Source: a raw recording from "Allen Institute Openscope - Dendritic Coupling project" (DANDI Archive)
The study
Awake head-fixed mice, free to run on a wheel, watch Gabor sequences or natural movies while a dual-beam two-photon mesoscope records two depths of a visual area at once. It asks whether coupling between apical dendrites and somata depends on how well visual input matches predictions.

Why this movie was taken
It is one of many recordings and was not chosen for what it shows. Male mouse 656228 (Cux2-CreERT2;Camk2a-tTA;Ai93, 102 days old), posteromedial visual area; GCaMP6f in layer 2/3 pyramidal neurons, brighter when calcium rises. Left: nominal 42 µm, aimed at apical dendrites (may include upper somata). Right: nominal 144 µm, aimed at cell bodies. Bright cells can ghost at the same spot in the other panel. Movies, with 1 s blanks between: 'worms' forward 0.8-9.8 s; 'Touch of Evil' forward then reversed 10.8-19.8 s, reversed then forward 20.8-29.8 s; 'worms' reversed then forward 30.8-39.8 s; 'flower' reversed then forward 40.8-49.8 s. Running (2.5 s means) is 0-5 cm/s. 160 frames, 0-50.12 s; raw 9.5 Hz, 3 frames averaged, motion-corrected and denoised; fixed contrast per panel, set separately. Scale not recorded; orientation may be rotated or mirrored.

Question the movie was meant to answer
Does activity in each plane change with the movies, playback direction, blanks or running, and are the planes related?

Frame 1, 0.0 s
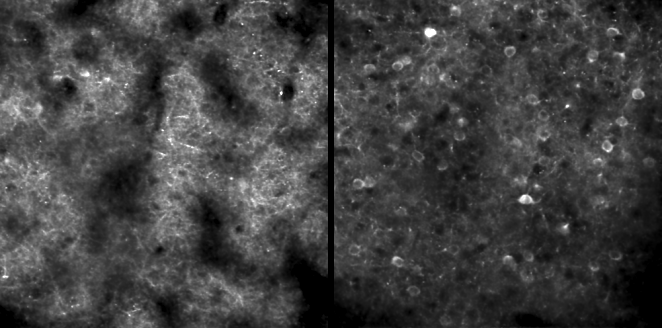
Layer 2/3 pyramidal neurons of a higher visual area are being read out at two depths. Their apical dendrites branch into tufts near the pia, where in other work long-range feedback arrives, while their somata integrate these and more local inputs and fire. Spikes open voltage-gated calcium channels, and calcium binding brightens GCaMP6f; in dendrites, local synaptic or regenerative events can do so too. The experiment asks whether tuft and soma signals move together as movies play forward, reversed, or stop.

In the shallow plane, fine labelled processes form a dense mesh of dendrites, probably mixed with axons, broken by dark branching gaps that are probably blood vessels or their shadows. In the deep plane, scattered somata appear mostly as rings because GCaMP stays largely in the cytoplasm and out of the nucleus, which suggests generally healthy cells.

The animal is in the blank before the first movie. Most somata are dim, consistent with sparse firing, while two are far brighter, one showing processes leaving its cell body. They may be firing, or may carry more indicator or a raised resting calcium; a single frame cannot separate these. Nor can it link any particular tuft process to a soma below.

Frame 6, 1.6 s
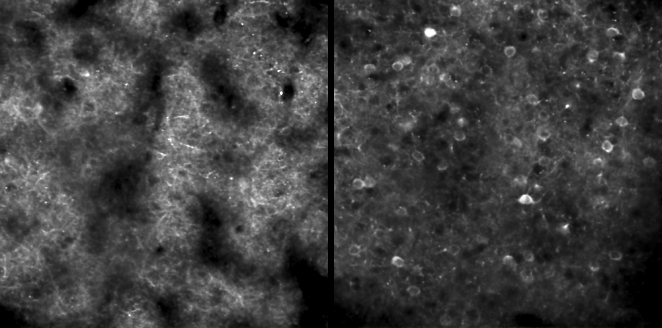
A small group of shallow processes beside a dark gap, probably a vessel, is finishing a calcium transient. Its segments are bright at 0 s and one brightens further at 0.3 s, but they have faded clearly by 0.6 s and mostly merged into the mesh by 0.9 s, while one neighbouring spot stays bright. Because the fall began before the movie started at 0.8 s, it probably reflects calcium being pumped out and GCaMP6f releasing it after spontaneous activity, or activity left from earlier input, rather than a response to "worms". Segments fading together could be branches of one neuron; a back-propagating spike or a local dendritic event would both fit.

Most somata hold steady across movie onset, so there is no broad somatic response in its first 0.8 s. The two brightest cells stay bright, which favours high resting calcium or indicator load over a single brief burst, though sustained firing remains possible. No obvious matching somatic transient accompanies the shallow event, but its parent soma may lie outside the deep plane.

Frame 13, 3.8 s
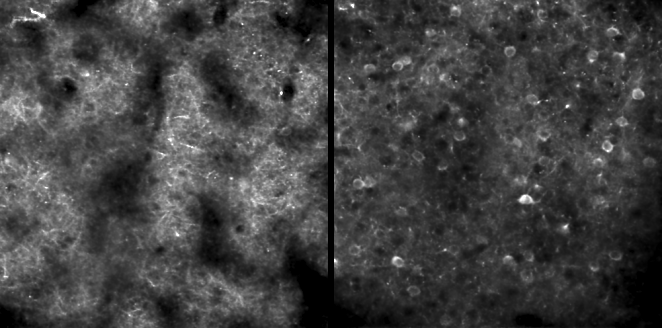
One of the two brightest layer 2/3 somata ends its activity about a second into "worms". Its GCaMP6f signal starts falling by 1.9 s, drops steeply by 2.2 s and is near that of its dim neighbours by 3.2 s, probably as firing stops or slows and calcium is cleared. This corrects the earlier preference for high resting calcium or indicator load in this cell: it was active, and had been since before the movie, so the movie cannot have started it. The other bright soma barely changes, so either reading still holds there.

At 3.8 s a branched shallow process near the edge of the field flares, having been dark at 3.5 s. Such a fast rise along connected segments suggests regenerative dendritic calcium entry or a back-propagating spike burst; an axon is possible. Small bright spots appear in the deep plane in the same frame, but nearer the corner, about a tenth of the field width to the side, while the deep tissue directly under the flare hardly changes. That offset is not what ghosting would give, so they are more likely a deeper part of the same neuron, whose soma may lie outside the field. Most other somata stay steady, so activity remains sparse.

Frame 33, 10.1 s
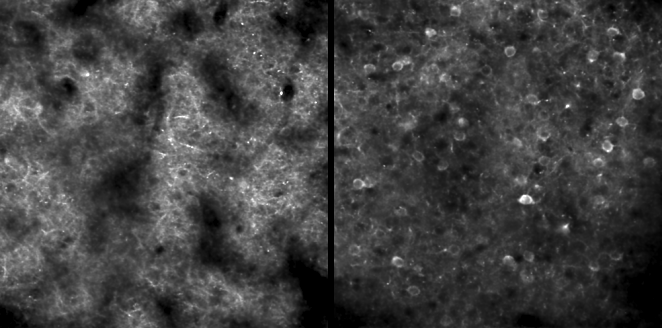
Layer 2/3 neurons are firing sparsely and at different times while "worms" plays, so each probably has its own drive. One soma flares at 4.1 s and has faded by 4.7 s. Another is dim until about 5.4 s, intensely bright at 6.0-6.3 s, much fainter by 6.9 s and near baseline by 7.9 s, as expected for a brief spike burst followed by calcium clearance. The cell touching it barely changes. The soma that fell silent by 3.2 s fires again: it is partly raised at 5.7-6.0 s, surges at 6.9-7.3 s and stays high to 9.1 s, which suggests sustained firing. Its fall begins by 9.5 s, just before the movie ends.

The earlier dendritic flare and its deep-plane spots have faded by about 4.7-5.0 s. Meanwhile several separate shallow segments along the same edge, and one on the far side of the field, light up at 4.1-4.7 s. One lies roughly above the second soma, but it peaks at 4.4 s and is back near baseline by 5.0 s, before that soma starts to rise, so it is probably another neuron's dendrite and not a tuft leading the burst.

The persistently bright soma holds steady, favouring indicator load or high resting calcium. The early blank brings no broad change.

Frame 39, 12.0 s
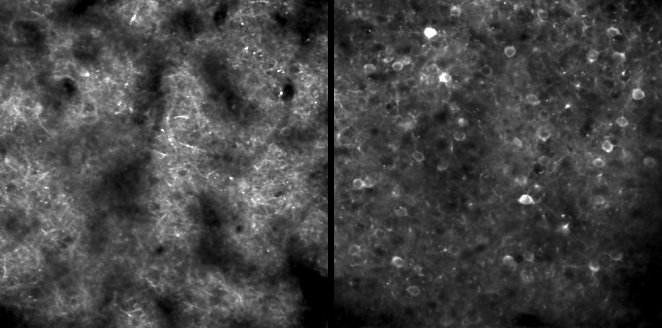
Several layer 2/3 somata fire in staggered succession soon after "Touch of Evil" begins at 10.8 s, a denser run of activity than the preceding blank. One soma flashes at 11.0 s and has largely faded by 11.3 s, as a few spikes would produce. Another, the cell touching a dimmer neighbour that burst at 6.0 s, is raised more weakly at 11.3 and 11.7 s and falls by 12.0 s. A third, the soma already active in the opening blank and late in "worms", surges again by 11.7 s. At 12.0 s a fourth suddenly flares and a cell on the far side of the field brightens modestly. Strong rises suggest spike bursts opening many calcium channels.

This timing fits visual drive. However, two of these cells also fired during "worms", one of them before any movie, so they are not picking out a feature unique to this film, and one presentation cannot exclude coincidence. Most somata, including the persistently bright one, barely change.

In the shallow plane, fine processes brighten at 12.0 s near, but not directly over, the two flaring somata. The offset argues against ghosting. They could be tuft branches invaded by back-propagating spikes, though no connection is visible.

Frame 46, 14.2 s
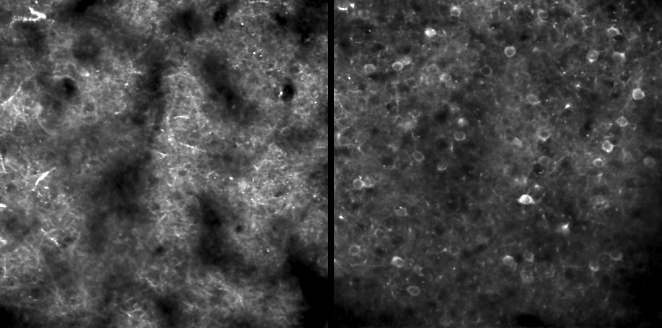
Layer 2/3 activity passes from a few somata to a cluster of shallow processes as "Touch of Evil" continues. The soma that flared suddenly at 12.0 s is still bright at 12.3 s and mostly faded by 12.6 s, as after a short burst. The distant cell peaks at 12.3 s and also fades quickly. The third soma stays bright until about 13.9 s and drops clearly by 14.2 s, suggesting longer firing. Fine shallow segments near these cells dim by 12.6 s, matching the brief soma better than the sustained one, though the link remains unproven.

Along one edge, the corner process seen at 3.8 s flares again at 13.9 s with a second, separate branch, and more branches follow at 14.2 s as the second dims slightly. Several of the followers also lit up just after the corner process at 4.1-4.4 s, so the same small set of dendrites has been recruited twice in the same order, during different films. Shared input, or neurons that drive one another, could do this; back-propagating spikes and local dendritic events are both plausible. No soma beneath flares obviously, and the parents may lie outside the field. The deep spots near the corner return too, again displaced from the shallow process, which favours a deeper part of the same cell over ghosting.

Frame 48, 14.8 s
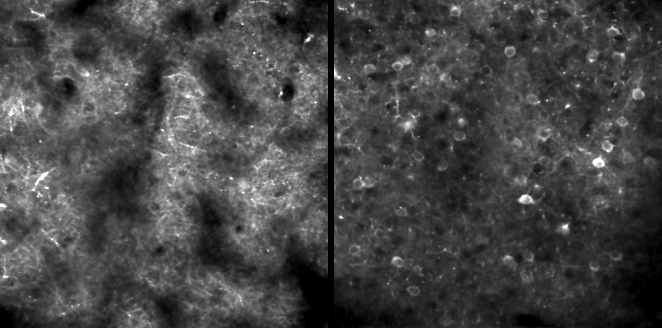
Two more layer 2/3 somata fire in turn about four seconds into "Touch of Evil", before the playback reversal if that comes midway. The first flares by 14.5 s together with the branches around its cell body, then dims slightly by 14.8 s. Soma and proximal dendrites lighting up within one frame suggests a spike burst invading the dendrites. The second is still a dim ring at 14.5 s and intensely bright at 14.8 s, along with a short process nearby that may be its dendrite. Its close neighbour barely changes, again pointing to cell-specific drive. A third cell, bright at 14.2 s, has faded by 14.5 s.

In the shallow plane the corner process is decaying, while a thin arched process and a cluster near the edge brighten at 14.5 s. A short segment near the opposite edge brightens through 14.8 s; it also joined the edge branches at 4.1 s, completing the repeat. At 14.8 s two further shallow segments well to the side of the second soma begin to brighten in step with it. None of these lies directly over either flaring soma. Obliquely running tufts could explain that, but separate neurons are equally possible.

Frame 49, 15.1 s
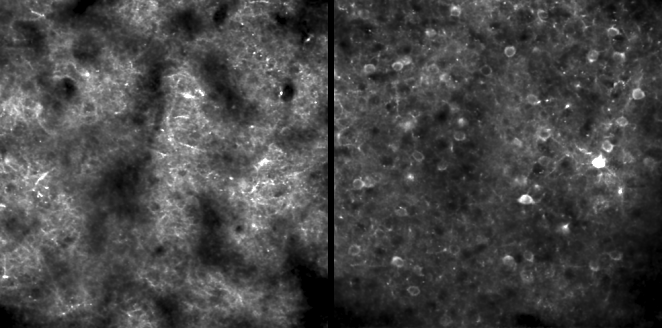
The soma that switched on at 14.8 s intensifies further by 15.1 s, with the short process beside it and finer processes around it also brighter, as expected if continued spiking drives calcium into its proximal dendrites. The shallow plane is at its busiest so far, with about 28 separate bright sites against 8 at 13.9 s, so several neurons or their inputs are probably active together. A compact patch lights up at almost the same lateral position as the soma, with branching segments nearby. Spikes invading the cell's own apical branches would explain it, although the patch itself could be partly ghosting.

The two segments that began to brighten with this soma at 14.8 s also peak now. They lie too far to the side to be ghosts, and they rise and peak in the same frames as the soma's proximal dendrites, so they are good candidates for its tuft, though their parent remains unproven.

The soma that flared at 14.5 s is fading, and its branches have dimmed sharply, probably because thin dendrites, with more membrane per volume, clear calcium faster. The thin arched shallow process also fades, on a different schedule. Most somata stay unchanged.

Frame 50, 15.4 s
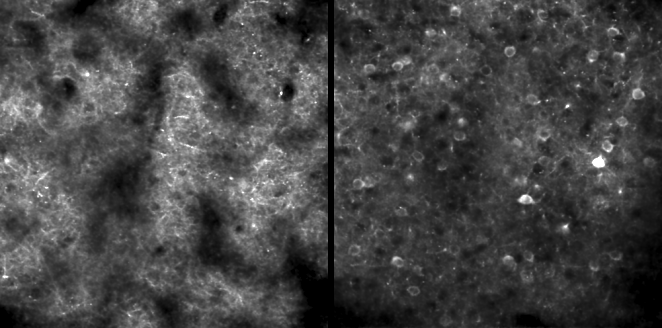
The strongly firing layer 2/3 soma is probably at or past the end of its spike burst. Its cell body is still intensely bright at 15.4 s, but the short process beside it and the finer branches around it have dimmed sharply since 15.1 s. This repeats the pattern in the cell that flared at 14.5 s and fits thin dendrites clearing calcium faster than the soma; in layer 5 neurons, too, somatic calcium signals rise and decay more slowly than dendritic ones [PMC6974354]. Any early somatic decline could be hidden because the signal is saturated.

The shallow patch over this soma and the branching segments nearby have lost about half their rise. A ghost should follow the soma, so this loss while it stays bright favours real apical calcium, subject to the same saturation limit. Fading in step with the proximal branches fits invasion by one back-propagating burst, but continuity remains unseen.

The two shallow segments farther to the side have also lost half or more of their rise, matching this soma's proximal branches in onset, peak and decay. That strengthens the case that they belong to the same cell. Most other somata hold steady.

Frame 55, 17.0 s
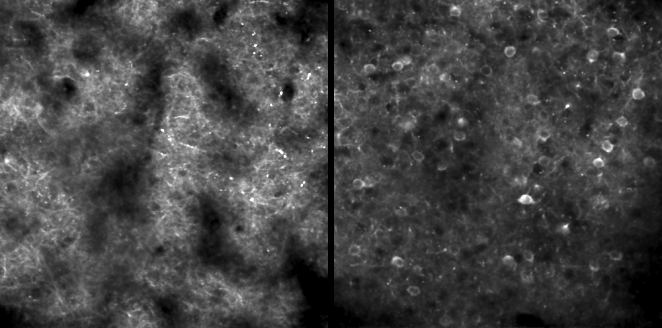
The strongly firing layer 2/3 soma has stopped or sharply slowed its spiking and is clearing calcium. Its saturated cell body shows cytoplasmic detail again by 15.8 s, then fades more gradually to near its close neighbour's level by 17.0 s. The soma thus outlasts its fine branches, supporting faster dendritic clearance. If the playback reversal falls midway, near 15.3 s, the burst ended around then, but one trial cannot link them. Most other somata hold steady, so the reversal brings no broad somatic response.

In the shallow plane, the corner process and nearby cluster finish fading, while several separated groups of spots and short segments on the opposite side flare together between 16.4 and 16.7 s and stay bright at 17.0 s. Their shared onset suggests tuft branches of one neuron crossing the plane, though boutons along an axon are possible. No deep soma flares with them, so the source may be local dendritic events or a soma outside the imaged plane.

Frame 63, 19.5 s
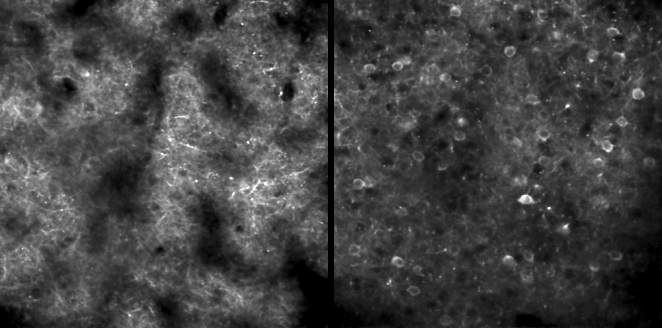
The scattered shallow spots that flared together now decay together: they are already weaker at 17.3 s and mostly gone by 18.0 s. A shared rise and fall supports a common source or input. Their beaded look fits boutons on an active axon at least as well as the tuft branches I favoured at 17.0 s.

Activity then shifts to a different shallow structure. Continuous branching processes start to light up at 18.9 s and brighten over more of their length by 19.5 s, as expected for a tuft with calcium entering several branches at once. A back-propagating burst or a dendritic spike could do this. Some of these branches also brightened at 15.1 s, but the soma that burst then is now at baseline, so they probably belong to another neuron or are now active without it. The flare precedes the 19.8 s blank, so movie offset did not trigger it.

In the deep plane, one soma far from this tuft brightens briefly at 18.6 s and fades by 19.5 s. Another, close by, is raised from about 17.7 to 18.9 s and is fading as the tuft peaks. A third, a blurred and probably out-of-focus cell body far away, begins a slow rise at 18.9 s. None follows the tuft's time course, so the planes remain only loosely matched here.

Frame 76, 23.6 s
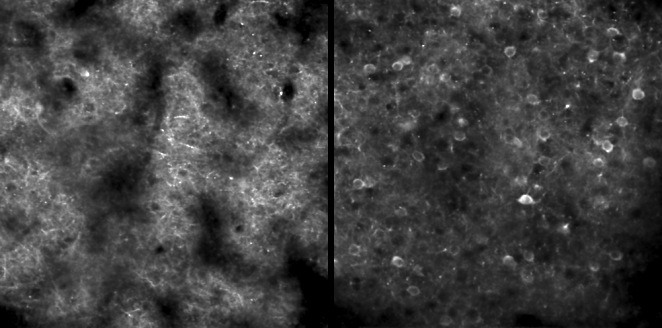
The active apical tuft stops responding and clears its calcium during the blank. Its branches fade together between 19.5 and 20.2 s and have merged into the mesh by 20.8 s. Because most of the loss comes within 0.7 s, it was probably a single burst or dendritic spike, and a shared decay supports connected branches of one neuron. It began before the movie ended, so its end need not be an offset response.

The blurred soma that began rising at 18.9 s does something slower: it peaks near 19.9 s, stays raised through the blank and the restart, and returns to baseline only by about 23 s, suggesting prolonged weak firing that neither event interrupts. Other somata stay quiet at 20.8 and 21.4 s as "Touch of Evil" restarts in reverse. At 22.1-22.4 s one beside the persistently bright cell flares, fading by 22.7 s, while the cell touching a bright neighbour, raised earlier near 18 s, peaks at 22.7 s and weakens by 23.6 s. The sparser start than at 10.8 s could reflect different opening scenes, adaptation or chance.

Shallow activity is limited to isolated spots, possibly boutons or spines. The mouse averages 5 cm/s from 20 to 22.5 s, its fastest in the recording, so running brings no broad tuft or somatic activation here.

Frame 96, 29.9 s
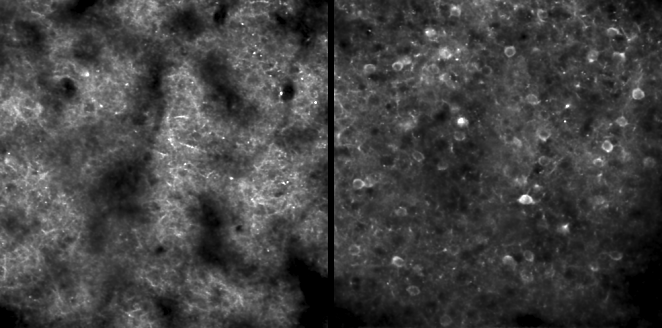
Layer 2/3 output stays sparse through most of the reversed-then-forward "Touch of Evil", then several neurons fire late. The somata show no clear new activity at 24.6 or 25.8 s, and only a few shallow spots, perhaps boutons, brighten at 25.5-26.2 s, so a reversal near 25.3 s, if it comes midway, again brings no broad response. The soma that was active in the opening blank, late in "worms" and from 11.7 to 14.2 s then fires once more: it rises from 26.8 s, is partly bright at 27.1-27.7 s, saturates at 28.1-28.4 s and is fading by 29.0 s, as a stepped spike burst followed by calcium clearance would produce. It is probably an intrinsically active cell with no single preferred film. A neighbouring soma with the fine processes around it, and another cell farther away, are rising by 29.6 s and bright at 29.9 s. Both begin before the movie ends at 29.8 s, so they are not offset responses.

In the shallow plane the corner process flares again at 29.0-29.3 s, this time with little of its earlier company, and is gone by 29.9 s. The deep spots flare with it, displaced as before, so they are probably part of the same neuron. Neither late soma has an obvious tuft partner.

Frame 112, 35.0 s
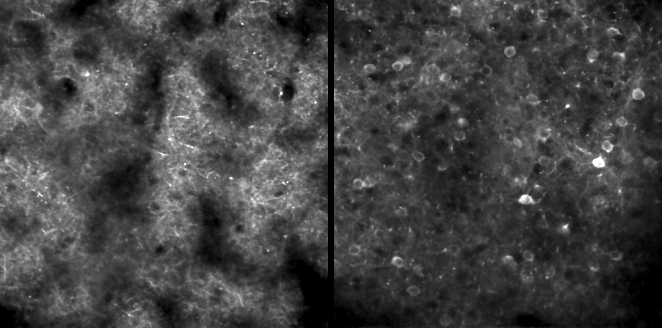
Layer 2/3 output falls quiet, then one neuron fires strongly. The soma that flared by 29.9 s, the fine processes around it and the more distant active cell have largely faded by 30.9 s, probably after brief bursts followed by calcium clearance. Reversed "worms" then brings no broad somatic response.

A deep cell cut by the field edge rises at 32.8 s and stays bright to about 34.0 s. A short shallow segment and another at the edge are bright at 33.1-33.4 s and faded by 34.0 s. The corner process starts at 33.7 s and flares intensely at 34.0 s, again with its displaced deep spots, fitting a dendritic spike or back-propagating burst in a neuron whose soma is unseen. Its flares in three different clips, at 3.8, 13.9 and 33.7 s, each began about 3 s after movie onset; this could be a slow input or chance, but not one particular scene.

By 35.0 s the soma that burst at 14.8-15.4 s, a dim ring at 34.0 s, is saturated again, with dendrites fanning out from it, as expected if a spike burst invades them. Its close neighbour stays steady. Above and to the side, the same shallow segments that brightened with it at 15.1 s start to rise. The burst precedes the reversal if that falls midway, near 35.3 s, so it would not be a response to it.

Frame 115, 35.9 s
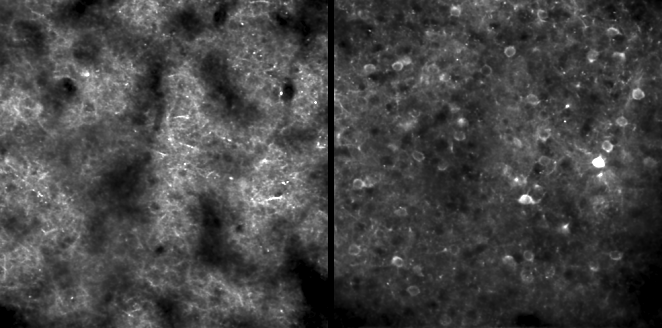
The strongly firing layer 2/3 soma continues its burst, and its dendrites reach their calcium peak at 35.3 s, when the cell body is fully saturated and its fine branches stand out most. The branches dim sharply by 35.6 s and further by 35.9 s while the soma stays saturated, so spiking has probably slowed, with thin dendrites again clearing calcium faster.

Its shallow partners peak in the same frame. A patch almost directly over the soma, a spot nearby and two segments well to the side all brighten at 35.3 s, in the same places as at 15.1 s. The offset segments cannot be simple ghosts, and they have now followed this soma through both of its strong bursts, rising and falling with its proximal branches. This is the clearest evidence yet of soma-tuft coupling, as a back-propagating burst would produce, although no connecting trunk is visible. The patch itself stays more than half raised at 35.9 s, as the saturated soma does, so part of it is probably ghosting.

A separate short shallow process flares by 35.9 s without following this soma, and the deep cell beside the persistently bright one brightens modestly in the same frame. Most somata hold steady across the presumed reversal near 35.3 s, so there is still no broad response.

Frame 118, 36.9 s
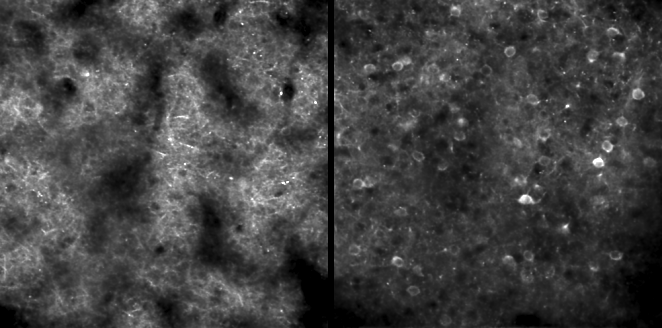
The strongly firing layer 2/3 soma is now clearing calcium, with no sign of renewed spiking. Its cell body is still saturated at 36.3 s, begins to show internal detail by 36.6 s, and by 36.9 s is a bright cytoplasmic ring around a darker nucleus. The short process beside it and the fine branches around it dim gradually over the same second. Their main drop came by 35.6 s, so this soma again outlasts its dendrites, as expected if thin processes with more membrane per volume extrude calcium faster. Saturation hides when the somatic decline actually began.

The shallow patch over this soma is still half raised at 36.6 s and then falls in step with the cell body. The offset shallow segments are near baseline by about 36.3 s, like the proximal dendrites. The late part of the patch is therefore best read as ghosting, and the offset segments as the real tuft signal.

The separate shallow process that flared by 35.9 s is still bright at 36.3 s, faint by 36.6 s and lost in the mesh by 36.9 s, probably in another neuron.

The close neighbour, the persistently bright cell and most other somata hold steady. More than a second after the presumed reversal, forward "worms" has still recruited no broad response.

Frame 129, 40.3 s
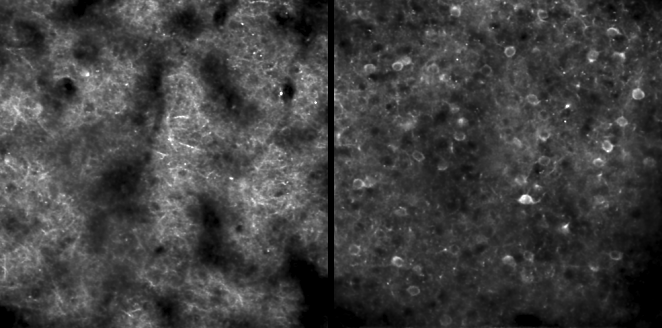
The strongly firing layer 2/3 soma finishes clearing its calcium and stays quiet. Its GCaMP6f signal drops steeply between 36.9 and 37.5 s, and by 38.1 s it is a modest ring dimmer than its close neighbour, changing little afterward. This single uninterrupted fall fits calcium extrusion and release from the indicator after spiking stopped, with no second burst. The neighbour and the persistently bright cell hold steady into the blank, which for the latter again favours indicator load or high resting calcium.

Small spots beside another soma brighten at 37.2-37.8 s and fade by 38.5 s while its cell body barely changes. They could be a local dendritic event, but may equally be boutons of a passing axon.

In the shallow plane, a compact cluster still bright at 37.8 s has mostly faded by 38.5 s, with no matching soma below. One soma that has flashed several times before gives a weak, brief signal at 39.7 s; it appears before the movie could have ended, so it is not an offset response. Half a second into the blank, neither plane shows a broad offset response. The late part of forward "worms" drove little visible firing in this population.

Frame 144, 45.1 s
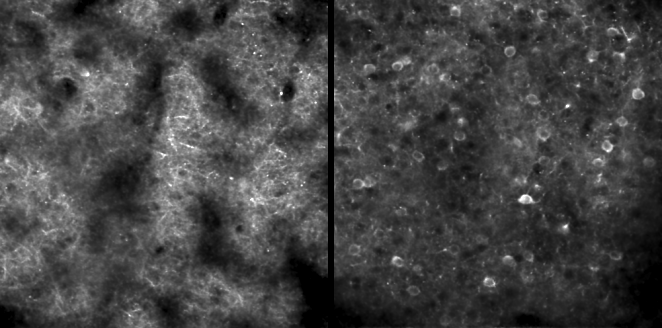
Layer 2/3 output stays sparse through most of reversed "flower", then one previously inconspicuous neuron fires. Its soma is lost in the background through 44.4 s, barely visible at 44.8 s and a bright cytoplasmic ring with a darker nucleus by 45.1 s, so a spike burst probably began within about 0.3 s. The onset is more than four seconds into the movie and before the reversal, if that falls near 45.3 s, so neither movie onset nor reversal readily explains it. A particular scene or ongoing internal activity could.

A short process near a field corner of the deep plane also brightens by 45.1 s while the soma beside it barely changes. It may be another neuron's dendrite, and no bright shallow structure sits above it to ghost.

In the shallow plane one long thin process near the edge brightens at 40.7 s, just before the movie begins, peaks at 41.3 s and fades by about 42 s, with nothing beneath it in the deep plane. It fits an active axon or a dendrite of an unimaged cell, and its start rules out the movie as trigger. Otherwise there are only small spot-like changes, with no clear tuft flare over the newly active soma. The persistently bright cell holds steady.

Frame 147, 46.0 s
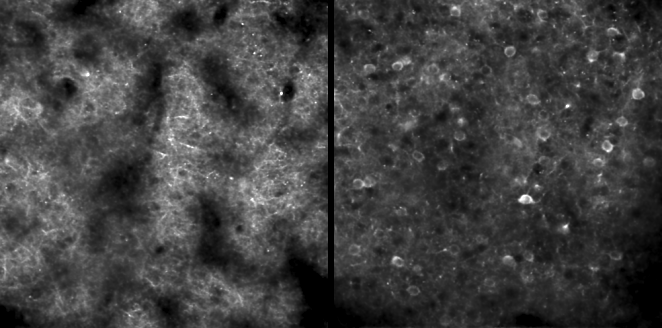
The newly active layer 2/3 soma has already stopped firing and cleared its calcium. Its ring is slightly weaker at 45.4 s, much weaker by 45.7 s and almost lost in the background by 46.0 s, as expected after a brief burst rather than sustained spiking. The short process near the deep field's corner fades faster, dimming by 45.4 s and nearly gone by 45.7 s. This fits a thin neurite clearing calcium quickly, though its parent remains unknown.

A compact irregular cluster in the deep plane, already rising at 45.1 s, peaks at 45.4 s, when a shallow segment and several spots flash around the corresponding lateral position. The spots fade by 45.7 s; the deep cluster lasts until about 46.0 s. Their offset argues against ghosting. However, these are the same shallow spots that flared together at 16.4-17.0 s, when the deep cluster stayed at baseline, so they probably belong to a different source, such as one axon or tuft recruited twice, and the coincidence here need not mean one neuron. Both began just before the presumed reversal near 45.3 s, so it did not trigger them. Most somata, including the persistently bright one, hold steady, so the reversal again recruits no broad response.

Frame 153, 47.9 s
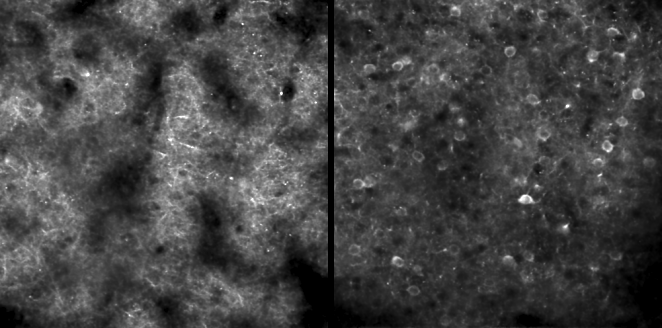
Layer 2/3 output stays sparse as "flower" continues in what should be its forward half, with only one soma showing a small event. This is the neuron that burst strongly at 14.8 and 35.0 s. A dim ring at 46.0 s, it brightens modestly at 46.3-46.7 s and is nearly back to baseline by 47.0 s. A few spikes, followed by calcium clearance, would produce such a weak, short signal. The shallow segments that flared with its two strong bursts stay at baseline this time. That fits apical branches following only intense firing; in layer 5 neurons in slices, distal dendrites gave reliable calcium signals only when somatic spiking exceeded 50 Hz [PMC6974354]. A short spot beside the soma begins to brighten at 47.9 s, when the cell body is already back near baseline. It could be one of that cell's dendrites, but a separate neurite is at least as likely.

In the shallow plane, a row of separate small spots appears at 47.6 s and has largely faded by 47.9 s. Their shared, very brief onset and beaded spacing fit boutons along one active axon, although short stretches of a dendrite crossing the plane are possible. No soma below flares with them.

The continuous shallow branches, the persistently bright soma and most other cells hold steady, so roughly two seconds past the presumed reversal no broad response has developed at either depth.

